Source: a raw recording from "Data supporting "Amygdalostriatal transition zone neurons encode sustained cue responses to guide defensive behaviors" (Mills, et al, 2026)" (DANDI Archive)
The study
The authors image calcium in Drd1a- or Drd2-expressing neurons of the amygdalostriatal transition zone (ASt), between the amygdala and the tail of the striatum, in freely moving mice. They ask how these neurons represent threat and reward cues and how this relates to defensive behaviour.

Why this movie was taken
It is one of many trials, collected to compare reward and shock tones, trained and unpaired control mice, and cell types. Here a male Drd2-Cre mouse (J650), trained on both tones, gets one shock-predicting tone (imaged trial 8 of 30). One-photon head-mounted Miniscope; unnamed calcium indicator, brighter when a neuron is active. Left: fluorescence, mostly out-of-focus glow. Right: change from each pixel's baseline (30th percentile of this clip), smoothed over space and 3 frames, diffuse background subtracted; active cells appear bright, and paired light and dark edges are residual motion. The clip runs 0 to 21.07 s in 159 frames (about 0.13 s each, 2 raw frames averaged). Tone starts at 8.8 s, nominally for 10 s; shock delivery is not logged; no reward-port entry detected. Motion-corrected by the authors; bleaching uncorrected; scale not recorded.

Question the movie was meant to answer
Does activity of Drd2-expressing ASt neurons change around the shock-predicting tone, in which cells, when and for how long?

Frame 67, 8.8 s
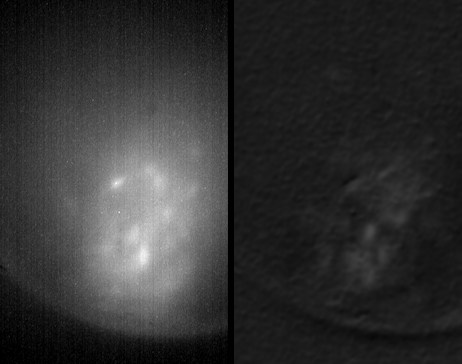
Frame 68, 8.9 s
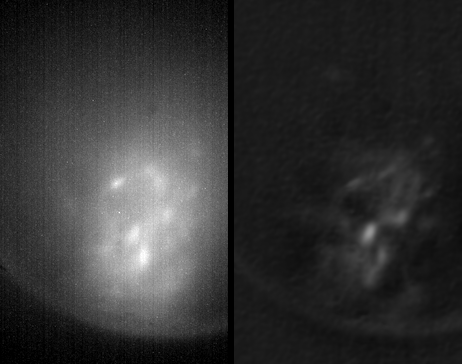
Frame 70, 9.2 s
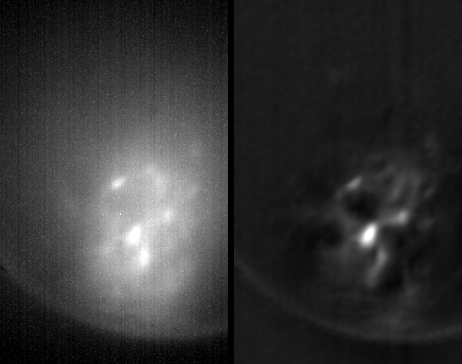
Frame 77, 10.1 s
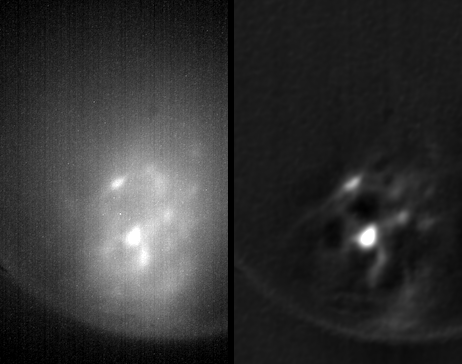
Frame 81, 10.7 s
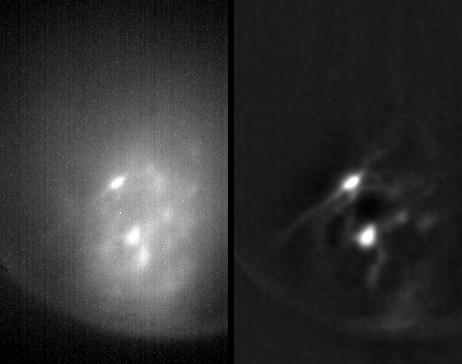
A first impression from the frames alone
Two neurons share a tone-onset rise but only one adds a second step during the dash. Seen: both cells rise from about tone onset. The lower one peaks near 9.9 s and fades, while the upper one levels off at 9.5-10.0 s and climbs again to about 10.9 s, as the lens-edge signal fades rather than grows. Overhead tracking puts the fastest movement at about 9.5-10.5 s. Inference: the upper cell may combine a sensory component with a movement, escape or unlogged shock component, whereas the lower cell is driven mainly by the first. It would be a single-cell case of cue and action signals meeting in one Drd2 neuron. One trial cannot separate these.

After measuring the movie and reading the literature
One cue-responsive neuron brightens a second time
In one trial of one mouse, two brain cells brightened when a shock-predicting tone began, and about 1.2 s later only one of them brightened again, around a burst of running; a single trial cannot show whether the running, the tone or something else caused that second rise.

Whether the second rise is caused by movement could not be tested: there is one trial, one dash, and no other trial of this mouse to open. The one fair comparison, J588, gave no support.

What is seen is clear. When the shock-predicting tone began, a broad patch brightened within one averaged frame. Of eight spots that rose at tone onset, one, the upper neuron, rose a second time; the other seven fell. Its first modest rise levelled off from about 9.4 to 10.0 s, then climbed to a larger peak at 10.94 s. Rises of this speed did not occur in it before the tone (after the first second) or later in the clip. The lower neuron rose quickly, held until about 10.0 s and declined.

Display clipping is the main trap. The lower cell's core is at the ceiling through most of this period, but its never-clipped rim falls from 82.3 at 10.0 s to 74.8 at 10.94 s, so no second step is hidden. Image motion predicts small or negative changes in the upper cell and was stable when step two began. Both steps are in the fluorescence panel, so change-panel processing did not create them.

Several measurements weaken the single-neuron reading. General glow rose with the first step. Scaling the resting image explains part of it, and without motion correction its picture resembles the resting image (r 0.80) more than the second step (r 0.49). Correcting half the measured displacement raises the match in unclipped pixels to 0.88, full correction gives 0.58. An overlapping second cell remains possible.

The meaning of the second rise is open. A scheduled shock is unlikely: it co-terminates with the tone in training and imaging tones last 10 s, so it is expected near 18.8 s, where neither cell jumps. The fastest speed bin is 9.48-10.54 s, but the rise starts at 10.0-10.1 s and continues after the animal slows, and earlier slower running gave almost no signal. This speaks against a plain speed signal, not against escape vigour or stopping. A delayed cue response coinciding with the dash is at least as likely.

The source paper reports heterogeneous rapid and sustained Drd2 cue responses and, from electrophysiology, that cue outweighs darting, with under 20% of neurons encoding defensive bouts. PMC9897731 already found movement-onset responses in neighbouring indirect-pathway neurons and overlap of tone and movement coding in direct-pathway neurons. What is left as new is one example in one Drd2 ASt neuron.

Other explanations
1) Unlogged scheduled shock: about 3%. Shock co-terminates with the tone in fear training and imaging tones last 10 s, so it is expected near 18.8 s; co-termination in the imaging sessions is inferred. Neither cell jumps there (14.1 -> 11.6; 10.5 -> 9.3).
2) Motion or focus made step two: about 5%. Shifting the resting image predicts -7 to +2 raw units, against about +12 seen; the step begins before the image returns.
3) Step one is glow or a brighter resting image, not this cell's firing: about 25%. Residual rms for the plateau: shift only 2.93, scaled resting image 2.17, active-cell template 1.89, both 1.59. Against the cell reading: with no shift correction the step-one picture resembles the resting image (r 0.80) more than step two (r 0.49).
4) A second overlapping neuron supplies step two: about 20%. Footprint match between steps in unclipped pixels is 0.37, 0.88 or 0.58 depending on whether no, half or full measured displacement is corrected; undecided.
5) Lower cell has a hidden second step under clipping: about 5%; unclipped rim and fits show none.

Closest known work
Nearest: PMC9897731 (opened), ventral tail striatum imaging in fear learning. Indirect-pathway (Adora+) neurons respond to movement onset, in larger numbers during the tone; about 8% respond to tones; tone and movement responses overlap substantially in D1R+ neurons at recall, and a Venn diagram covers Adora+ overlap. Same: tone and movement signals in neighbouring striatal cell types. Differs: region label, movement onset rather than a dash. Left as new: only a single-trial example in one Drd2 ASt neuron.
PMC13592531 (opened): the source; varied sustained cue responses and a minority of motor-related units; averaged over trials.
PMC13418543 (opened in part): dorsolateral D1/D2 cells with cue, movement and postaction responses in a lever task; no threat.
PMC7884702, PMC13365514 (abstracts only): corticostriatal control of freezing and flight.

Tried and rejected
Small-core ROI alone: clipped in the lower cell, so rim pixels and unclipped template fits were used. Three assumed template offsets all gave two steps, plateau about 10-20 and peak about 32-41. Shift-only and brightness-scaling models of the upper cell. Footprint comparison of the two steps: inconclusive, depends on motion correction. One phase-correlation attempt failed on a library argument, replaced by normalised correlation. Onset listing in five movies; J670 and J633 too noisy to use.
Processing of the movie: the left panel has no baseline, temporal smoothing or background subtraction beyond averaging 2 raw frames, and shows both steps, so the change-panel processing did not create them. The 30th-percentile baseline is constant in time. The 25 px background subtraction can make neighbours look darker, and 3-frame smoothing blurs change-panel onsets. Rigid motion correction leaves residual shifts. A single excerpted trial could make a chance coincidence look meaningful.

